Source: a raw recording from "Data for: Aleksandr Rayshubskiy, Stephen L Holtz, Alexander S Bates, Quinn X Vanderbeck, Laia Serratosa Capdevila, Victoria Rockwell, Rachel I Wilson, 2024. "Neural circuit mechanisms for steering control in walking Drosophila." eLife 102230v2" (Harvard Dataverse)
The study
The authors study neural circuits for steering in walking Drosophila. This deposit holds 177 two-photon trials of the central complex, from four experimental and four control flies. From file labels, pump puffs (presumably ATP) were meant to activate P-EN1 neurons through the ATP-gated channel P2X2; controls lack the P-EN1 driver.

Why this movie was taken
It is one trial of that collection, not chosen for its content: experimental fly 17, trial 32, inferred to be tethered on a ball. Top: green, inferred GCaMP6f (calcium) in E-PG compass neurons; magenta, red detector, source unknown. Bottom: green dF/F of the same field, black-red-yellow-white for 0 to 3.3, relative to each pixel's 20th percentile. 250 frames, 0.2421 s each, cover 0 to 60.5 s. Inferred puffs at 10.6, 32.6 and 54.8 s, from an unlabelled rig channel; substance, dose and site are not recorded. Each frame averages 3 volumes of 16 planes (nominal step 4 µm), so depths overlap. Smoothed, not motion-corrected: brain movement can also change dF/F. Neuropil unnamed (possibly the ellipsoid body); scale and orientation unknown; walking not shown.

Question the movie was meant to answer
Does the level or position of calcium signal in E-PG neurons change over the trial, and does any change relate to the puff times?

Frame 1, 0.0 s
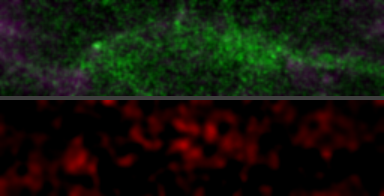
E-PG neurons are the fly's heading compass. In other work, each one samples a wedge of the ellipsoid body and sends an axon to the protocerebral bridge and gall; recurrent excitation and broad inhibition confine their activity to one "bump" that tracks heading. P-EN1 neurons receive E-PG input in the bridge and project back to the ellipsoid body with an angular offset, so that when turning makes one side more active, the bump is pushed around. Here P-EN1 cells should carry P2X2, a cation channel opened by ATP, which fly neurons are not expected to respond to through a receptor of their own. A puff should therefore depolarise P-EN1 cells and test whether they can displace or strengthen the E-PG bump.

The first puff is still 10.6 s away, so this is spontaneous activity. GCaMP fills an arched neuropil, probably part of the ellipsoid body, and is brightest along one flank, but raw brightness mixes calcium with expression and depth. The E-PG arbors are near their own baseline: dF/F is low and patchy, somewhat denser in the middle of the arch, with a separate patch near the opposite flank. No compact bump stands out; weak activity, overlapping depths or smoothed detector noise could each explain that.

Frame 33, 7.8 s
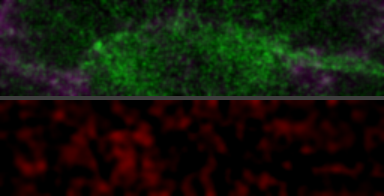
E-PG activity travels around the arch on its own before any puff. By 1.2 s, calcium gathers into a broad patch in the flank that was already brighter in raw GCaMP; by 1.5–1.7 s its centre has slid to the top of the arch, and by about 2 s that flank is back at baseline while a weaker patch lies in the opposite half. The signal there is dim and broken up at times but still favours that side at 7.8 s.

An ordered passage through the middle of the arch in under a second looks like a bump sweeping around the ring rather than one patch dying and another starting. The compass circuit would produce this if the fly turned: P-EN input excites E-PG cells in neighbouring wedges while inhibition silences those left behind. The turn is a guess, since walking is not shown, and the signals are only modestly above flicker. The arch and the bright spot at its edge hardly shift, so sideways brain movement is an unlikely cause. The arch surrounds a dim centre and is cut off just below it, so part of the ring is probably out of view. Any puff effect must exceed this spontaneous drift.

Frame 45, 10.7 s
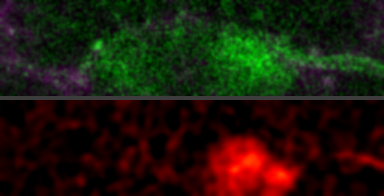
E-PG neurons in one flank switch on abruptly around the first puff (10.6 s). Before it, the weak activity on the opposite side fades, and from about 8.7 to 10.5 s the arch shows only scattered low dF/F, with no clear bump. By 10.7 s, in the first frame after the puff, a compact patch has reached dF/F well above 1, and raw GCaMP rises there too. It lies in the flank that was active at 1.2 s, but lower, against the edge of the field. The farther stretch of a neurite bundle leaving that side also brightens, perhaps E-PG axons bound for the gall.

The likely cause is ATP opening P2X2 in P-EN1 cells, which then excite E-PG arbors; GCaMP6f is fast enough to report this within a frame or two. Quiet up to the puff and strong calcium in the next frame leave little room for a chance start, although a coincident turn remains possible. A control fly without the P-EN1 driver showed no such rise after any of seven puffs in one trial, which argues against a mechanical or sensory response. Confinement to one flank could mean that few P-EN1 cells were reached, or that recurrent excitation and inhibition shaped the response into a bump. The landmarks barely shift, so sideways motion is an unlikely cause.

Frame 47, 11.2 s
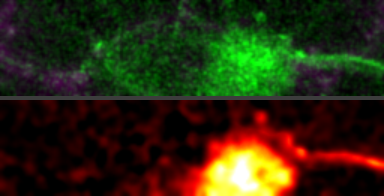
The E-PG response is still building half a second after the puff, and it stays on one side. Calcium in the active flank climbs from dF/F a little above 1 to the 3.3 display ceiling, far beyond the spontaneous patches seen earlier, while the patch's inner edge spreads toward the middle of the arch. The signal is still strong where the field cuts the neuropil, so the responding arbors probably extend out of view. The opposite flank stays near baseline, and its raw GCaMP does not measurably change.

This fits P-EN1 drive being amplified by the E-PG/P-EN loop. Inhibition, probably through Δ7 and ring neurons, may keep the rest of the compass quiet, but the opposite flank was already near baseline and shows no further fall. A puff reaching only one side would look similar, and GCaMP6f's own rise time adds to the gradual climb.

The neurite bundle and small spots near its root also brighten, so the active cells' axons are probably carrying the excitation out of the neuropil. One strand of the bundle lights up while its neighbour keeps its quiet brightness. That selectivity points to particular cells firing, not to a focus shift, which should alter both strands.

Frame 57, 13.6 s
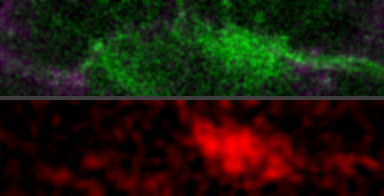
The E-PG response peaks at about 11.4 s, then declines in two stages while its centre moves around the arch. Calcium near the lower edge of the imaged neuropil falls first, between 11.9 and 12.4 s. The part nearer the top of the arch then brightens again to dF/F above 2 at 12.6–13.1 s, before dropping to about 1 by 13.6 s, with a faint extension toward the arch's middle. Seen from the arch's dim centre, the active site has swung by some 35–40° since the peak.

A uniform washout of ATP or slow GCaMP decay should dim the patch in place, so the ordered shift suggests that excitation passed to neighbouring E-PG arbors, as when P-EN cells push a bump. A turn by the fly could do the same, perhaps one provoked by the puff. The strand of the neurite bundle that lit at the peak fades while the arch rebrightens, and the remaining signal sits slightly to one side of it, as expected if different cells' axons are now active.

The opposite flank remains weak throughout, with no clear second bump. The response therefore outlasts the puff by about 3 s without yet crossing sides.

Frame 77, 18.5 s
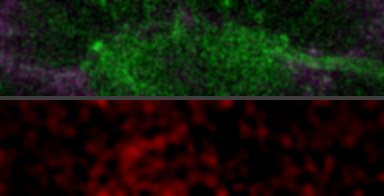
E-PG activity does not simply decay after the puff; it moves back and forth along the arch, then turns up on the other side. The patch weakens as its centre reaches nearly the top of the arch by 14.3–14.6 s, returns to mid-flank at dF/F near 1.5 at 15.3 s and is almost gone at 16.0 s. It rebuilds to a little above 1 by 17.7 s, again climbing toward the top, and fades within about 0.7 s. At 18.5 s the flank is at baseline and a weak, diffuse patch lies in the opposite half, where raw GCaMP has brightened by about a tenth.

Lingering ATP alone would hardly produce such cycles. More likely, the ring circuit is again moving and rescaling its bump, perhaps as the fly turns, walks and pauses. The last step could be the bump passing over the top into the other half, since one side loses signal as the other gains it, though the patch there is much weaker and the crossing itself is not caught. Raw GCaMP trading sides favours real redistribution. The rebrightening near 13 s, which I read as excitation passed on from the puff, could therefore be the first of these fluctuations.

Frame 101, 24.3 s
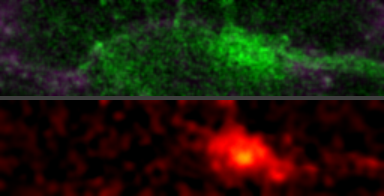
E-PG neurons can light up a compact bump without any puff. From 19.4 to 22.4 s the circuit stays quiet: weak activity on the opposite side and near mid-arch comes and goes. Slight dF/F returns to the puff-responsive flank at 23.3 s. Within the next second that flank reaches dF/F of roughly 1.6, with raw GCaMP rising in the same place. The patch starts nearer the top of the arch at 23.8 s and slides down the flank as it brightens.

This is nearly 14 s after the first puff and 8 s before the second, so leftover ATP is an unlikely cause. Probably the fly turned or began walking; in other work, the amplitude of the compass bump varies with turning speed (PMC5440168), and turning can bring it into view from wedges poorly sampled here. The landmarks hold still, which argues against sideways motion.

The bump differs from the first puff response. It takes most of a second to build instead of appearing within a frame, reaches about half the peak, and is centred higher in the flank, fading out before the edge of the field where the puff response was still strong. Activity in this flank is therefore not specific to P-EN1 activation, but its speed, size and exact place set the puff response apart.

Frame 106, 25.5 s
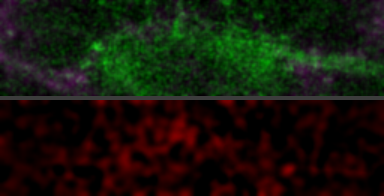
The spontaneous E-PG bump collapses within about a second and largely in place. Calcium in the active flank drops fastest at first, from dF/F near 1.6 to about 1 by 24.5 s, then fades more slowly to a faint, broad patch at 25.0 s and merges with the background by 25.3–25.5 s. The edge near the neurite bundle lingers briefly, but no bright focus travels along the arch.

GCaMP6f takes a few tenths of a second to decay, so the cells probably stopped firing, or nearly so, soon after the peak. The fly may have stopped moving, leaving recurrent excitation too weak to sustain a bump, or a turn may have carried activity into poorly sampled wedges. Raw GCaMP in the opposite flank rises slightly, with weak, scattered dF/F there and in mid-arch, which hints at a transfer but is too close to the flicker to show one.

The landmarks barely shift. This event was both weaker and briefer than the activity that followed the first puff.

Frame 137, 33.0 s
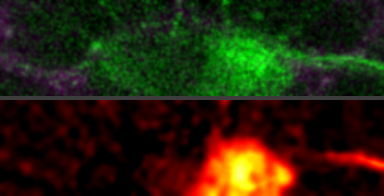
E-PG neurons in the same flank respond strongly again around the second puff (32.6 s). For about six seconds beforehand the compass is quiet: both flanks stay near baseline, with only flicker-sized patches. The flank is still at baseline at 32.6 s, reaches dF/F near 1 at 32.8 s and nearly 3 at 33.0 s, in a compact patch spreading toward mid-arch, with raw GCaMP rising there. The opposite flank shows at most a slight dip.

A second large response, starting in the first frame after the puff and out of quiet, strengthens the case for ATP exciting P-EN1 cells, which drive E-PG arbors. It rivals the first response and far exceeds the spontaneous bump near 24 s. It is also centred where the first puff's response was, low in the flank against the field edge, and not where the spontaneous bump sat. A site that repeats this closely suggests that the puff reaches the same P-EN1 cells and sets where the bump appears.

The farther stretch of one strand of the neurite bundle brightens before its root does, as at 10.7 s, consistent with active E-PG axons. Mechanical or sensory effects of the puff are unlikely to explain this, because a control fly without the driver showed no such rise.

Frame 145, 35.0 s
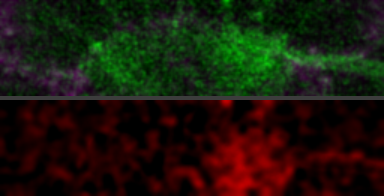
The E-PG response to the second puff peaks and then shuts off in place. Calcium in the active flank reaches the 3.3 dF/F ceiling by 33.3 s, about 0.7 s after the puff and close to the first response's delay, which supports a common puff-linked drive. It is strongest at about 33.5–33.8 s. Raw GCaMP, which barely saturates, is roughly a fifth brighter in the flank than at the first peak, so this response is probably the larger.

The neurite bundle and small spots near its root peak with the arbors, as expected if the same cells' axons carry the activity. The patch shrinks toward its lower core at 34.0–34.3 s, then falls from roughly 2.5 to about 1 by 34.7 s, and a faint remnant holds at 35.0 s. Given GCaMP6f's decay, E-PG firing probably dropped sharply, either as ATP cleared or as the bump lost recurrent support.

The centre hardly moves during the fall, whereas after the first puff it had begun climbing toward the top of the arch by a comparable time. The opposite flank stays near baseline, with no bump. So far no rebrightening has followed.

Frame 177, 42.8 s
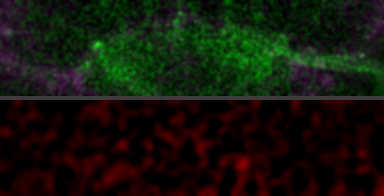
E-PG neurons in the puff-responsive flank re-ignite twice before the compass goes quiet, and each time the bump travels. Calcium recovers to dF/F near 1.5 at 36.2 s, peaks slightly above 2 at 36.7–36.9 s, then drops to about 1 as its centre climbs from mid-flank well toward the top of the arch by 37.9–38.2 s. It almost disappears at 38.9 s, returns to mid-flank near 1.5 at 39.6–40.1 s, climbs the same way as it fades at 41.3–41.8 s, and is at background by 42.8 s.

Steady ATP washout alone would not produce these cycles. A bump that repeatedly appears low in the flank and moves in the same direction looks like the ring circuit being rotated, probably by P-EN input during turns. Perhaps the puff displaced the heading signal and the fly turned to correct it, or lingering P-EN1 excitation keeps re-igniting the loop while the fly moves. The first of these bumps is larger than the spontaneous one near 24 s, which favours some lasting effect of the puff.

The opposite flank's raw GCaMP is a few per cent lower while the flank is active and recovers by 41.3–42.8 s. That could be inhibition or a trace of activity moving across, but no clear bump forms there. The landmarks hold nearly still, making sideways motion an unlikely cause.

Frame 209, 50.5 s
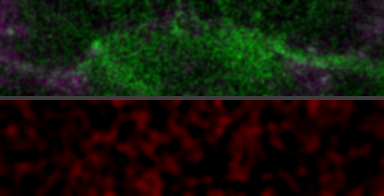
E-PG neurons in the puff-responsive flank keep switching on, mostly more weakly each time, until the compass is quiet again. Calcium gathers into a broad patch at dF/F about 1 at 43.7–44.2 s, peaks near 1.4 at 44.5–44.7 s, then weakens as its centre climbs almost to the top of the arch by 45.2–45.4 s. It returns to the flank near 0.8–1 at 46.7 s, leaves only faint signal at 47.9 s, recovers to roughly 0.6–0.7 at 49.3–50.1 s and is at background by 50.5 s.

The climb at 43.5–45.4 s repeats the movement seen after 36 and 39 s: the bump appears in the flank and passes to E-PG arbors nearer the top. Turns in a consistent direction would move it this way, although the fly's walking is not shown. The opposite flank shows no clear bump, and its raw GCaMP changes by only a few per cent. The landmarks barely shift, arguing against sideways motion.

These events run to more than 17 s after the puff. Lingering ATP seems unlikely this late; spontaneous compass activity, or walking set off earlier, fits better.

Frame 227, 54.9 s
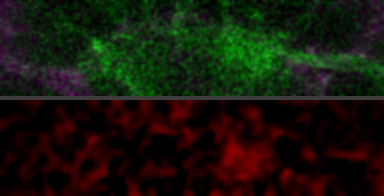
E-PG neurons in the puff-responsive flank form a weak bump before the third puff (54.8 s), so this onset cannot be its effect. From 51.3 to 53.7 s the compass is near baseline, apart from faint mid-arch patches at 51.8–52.7 s that are barely above flicker. At 53.9–54.2 s a compact patch reaches dF/F about 0.7–0.8, with raw GCaMP rising there. It sits in the middle of the flank, near where the spontaneous bump of 24 s was. The fly may have turned or started walking. By 54.7 s the patch has almost faded.

At 54.9 s the puff arrives and a patch of about 0.6 is present, still no brighter than the bump of a second earlier. Since this frame spans the puff, there has been little time for ATP to arrive, open P2X2 and raise E-PG calcium. The first two puffs also left the frame they fell in at baseline and were answered in the next. A thin streak along the neurite bundle is too weak to separate from noise. Any third response must be judged by growth beyond this bump.

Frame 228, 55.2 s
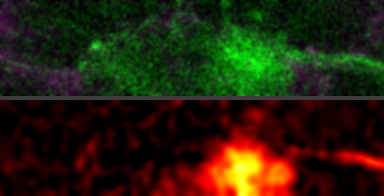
E-PG neurons in the puff-responsive flank now surge well beyond their pre-puff bump. In one frame, within about 0.4 s of the third puff, dF/F climbs from roughly 0.6 to about 2.5, and the active area widens, with raw GCaMP rising there too. Its centre drops from mid-flank, where the weak bump lay at 54.2 s, to the low site that answered the first two puffs. The spontaneous bump near 24 s needed most of a second to reach 1.6, so a third fast, puff-timed rise favours ATP driving P-EN1 cells, which excite E-PG arbors. The weak bump may have primed the recurrent loop, but it did not set where the response appeared.

The opposite flank stays near baseline and its raw GCaMP does not measurably change, so this response gives no clear sign of added inhibition there.

The neurite bundle brightens, mostly away from the arch, as it did at the start of the first two responses. Only one strand lights up, which points to the axons of particular E-PG cells and makes a focus shift an unlikely explanation.

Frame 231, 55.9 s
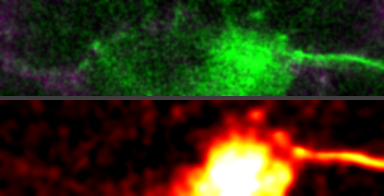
The E-PG response to the third puff keeps building, recruiting more of the same flank. Calcium in its core reaches the 3.3 dF/F ceiling by 55.4 s, roughly half a second after the puff and much like the first two responses. The active area then spreads upward and toward mid-arch through 55.9 s, with its centre nearly fixed and strong signal running to the edge of the field. Three strong responses at one site fit repeated drive from the same P-EN1 cells, amplified by the recurrent loop, although overlapping depths and smoothing make any bright patch look wider.

The opposite flank stays near baseline, and its raw GCaMP is unchanged. The puff therefore strengthens activity while moving its centre from mid-flank to a set place. In another trial of this fly, four puffs that found activity on the opposite flank moved it to this same site within about a second, as expected if local P-EN1 drive can pull the bump.

The neurite bundle now brightens through to its root, as do small spots nearby, probably active E-PG axons and branches. Its farther stretch led by a frame or two, too slow for spike conduction; the root's higher resting brightness or different calcium handling along the axon could account for the delay.

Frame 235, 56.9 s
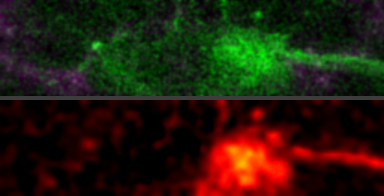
E-PG neurons in the responsive flank hold their peak until about 56.1 s, then lose calcium quickly, about 1.3–1.6 s after the third puff. The core drops from the 3.3 dF/F ceiling to roughly 2 by 56.6 s, and more slowly to about 1.8 by 56.9 s. The earlier responses also turned over 1–2 s after their puffs, so a brief ATP-driven excitation of P-EN1 cells is probably setting the timing, ending through clearance or P2X2 desensitisation. The slower late phase suggests that some E-PG firing persists, perhaps held up by the recurrent loop.

The lower part of the patch fades most, leaving its centre slightly nearer the top of the arch, as after the first puff. Excitation may be passing to neighbouring arbors, but uneven decay would look the same. The opposite flank gains no bump, so the activity has not crossed sides.

The neurite bundle fades with the arbors, as their axons should. It looks broader because the one strand that lit up no longer outshines its neighbour.

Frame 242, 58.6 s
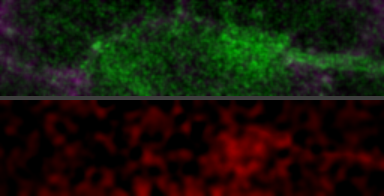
E-PG firing in the responsive flank holds up for a further half second, then falls toward baseline, about 2.5–3 s after the third puff. The core stays at dF/F 1.7–1.9 through 57.3 s, as though residual P-EN1 drive or the recurrent loop were sustaining it. It drops to about 1.1 by 57.8 s, then drifts down to a diffuse 0.6 or so by 58.6 s. Two falls separated by a plateau do not look like GCaMP6f decay from a single stop in firing; more likely the drive weakened in steps, with the bump losing support once excitation became too weak.

The centre keeps creeping toward the top of the arch as the signal fades, from low in the flank at the peak to about 20–30° farther round by 58.1–58.6 s. The first response moved the same way, which suggests excitation passing to neighbouring arbors as a bump rotates, though the shift is smaller here and uneven decay could contribute.

The neurite bundle fades with the arbors. The opposite flank stays near baseline, and no clear bump forms there.

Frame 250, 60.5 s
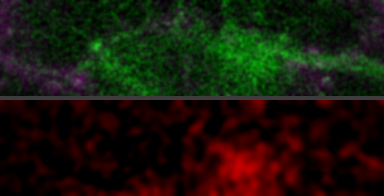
E-PG activity in the responsive flank does not settle for good by the trial's end; it thins almost to background at 58.8–59.0 s and then fluctuates. Calcium gathers to dF/F about 0.7–0.8 at 59.3–59.5 s, thins at 59.8 s, and rebuilds to a similar level by 60.5 s, with its centre now low in the flank, near the edge of the field. Raw GCaMP at 60.5 s agrees modestly, and the neurite bundle shows no clear dF/F rise.

The bump is probably being weakly re-excited by the recurrent loop or small movements, as in the fluctuations after the earlier puffs, or drifting back in from the part of the ring out of view. The gains are only slightly above flicker.

Over the trial, three puffs were each followed, from the next frame on, by a peak at the display ceiling at one site, larger than any other bump. Activity at other places and times was weaker, and after the first two puffs bumps repeatedly climbed from this flank toward the top of the arch. This supports P-EN1 drive both strengthening E-PG activity and setting where it appears. A control fly without the driver showed no rise after seven puffs, which makes a puff artefact unlikely, although one control trial is little.

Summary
E-PG neurons hold the fly's heading as a bump of activity. In other work, recurrent excitation with P-EN cells sustains the bump, inhibition confines it, and turn-related P-EN activity moves it; blocking P-EN output weakens it (PMC5440168). Here a weak patch swept from one flank over the top of the arch to the opposite half at 1.2–2.7 s, stayed there to about 7.8 s, then faded. In the first frame after each puff (10.6, 32.6 and 54.8 s) the first flank lit up strongly, always at the same low site against the edge of the field. It reached the 3.3 dF/F ceiling by about 11.2, 33.3 and 55.4 s and fell substantially within 2–3 s. Smaller bumps then came and went in that flank, up to about 2.1 at 36.8 s, repeatedly climbing toward the top of the arch. They lasted to about 18 s after the first puff and about 50 s after the second, and weak activity was present at 60.5 s. The opposite half showed only weak signal, notably at 18.5 s. The same flank also made a bump of about 1.6 near 24 s, far from any puff, and one of about 0.8 at 53.9 s; both sat higher in the flank than the puff responses. P-EN1 drive probably amplified the loop and set where it fired; turning or other spontaneous activity probably moved the later bumps.

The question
Largely answered for level, partly for position. E-PG calcium changes clearly in level: the three largest peaks each follow a puff, starting in the next frame and reaching the ceiling in roughly 0.5–0.7 s. The clearest case is 54.9–55.2 s, when a weak patch jumped from about 0.6 to 2.5 in one frame. Position also changes. Without puffs, activity crosses between flanks (1.2–2.7 s). With each puff it appears at one fixed site, even when a weak bump had just been centred elsewhere (54.2 s). Afterwards it moves toward the top (11.4–14.3, 36.4–38.2, 39.4–41.8 and 43.5–45.4 s). In another trial of this fly, all five puffs evoked activity at this site, four of them while the bump was on the opposite flank. A control fly without the P-EN1 driver showed no rise after seven puffs in one trial. P-EN1 activation is therefore the likely cause. The 24 s bump shows that puffs are not required for activity in this flank. Unseen walking, a ring partly outside the field, an unrecorded puff substance and a single control trial keep this short of proof.

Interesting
1. After the puffs, bumps repeatedly move from the low flank toward the top of the arch, by about 45–70° each time. The fly may be turning to correct a displaced heading signal, or P-EN1 drive itself may rotate the bump. Confidence is high for the movement, low for the cause. Aligning bump position with the fly's rotation on the ball would separate these.

2. The puff response always sits at one site, and in another trial of the same fly it does so wherever the bump was before. This favours local P-EN1 activation that relocates the bump over simple amplification of an existing one. Confidence is moderate to high. Moving the puff pipette along the protocerebral bridge should move the site.

3. One strand of a neurite bundle brightens with the puff peaks, its farther stretch leading at each onset, while the neighbouring strand stays unchanged. When the bump is higher in the flank, the signal lies slightly to one side. This fits E-PG axons ordered by the wedge they serve, and it argues against a focus shift. Confidence is moderate. Fast imaging with a structural marker, tracing the strands to the gall, would test it. By contrast, inhibition of the opposite flank is not shown: its raw GCaMP is unchanged within noise at the first and third puffs and only about 3% lower at the second.

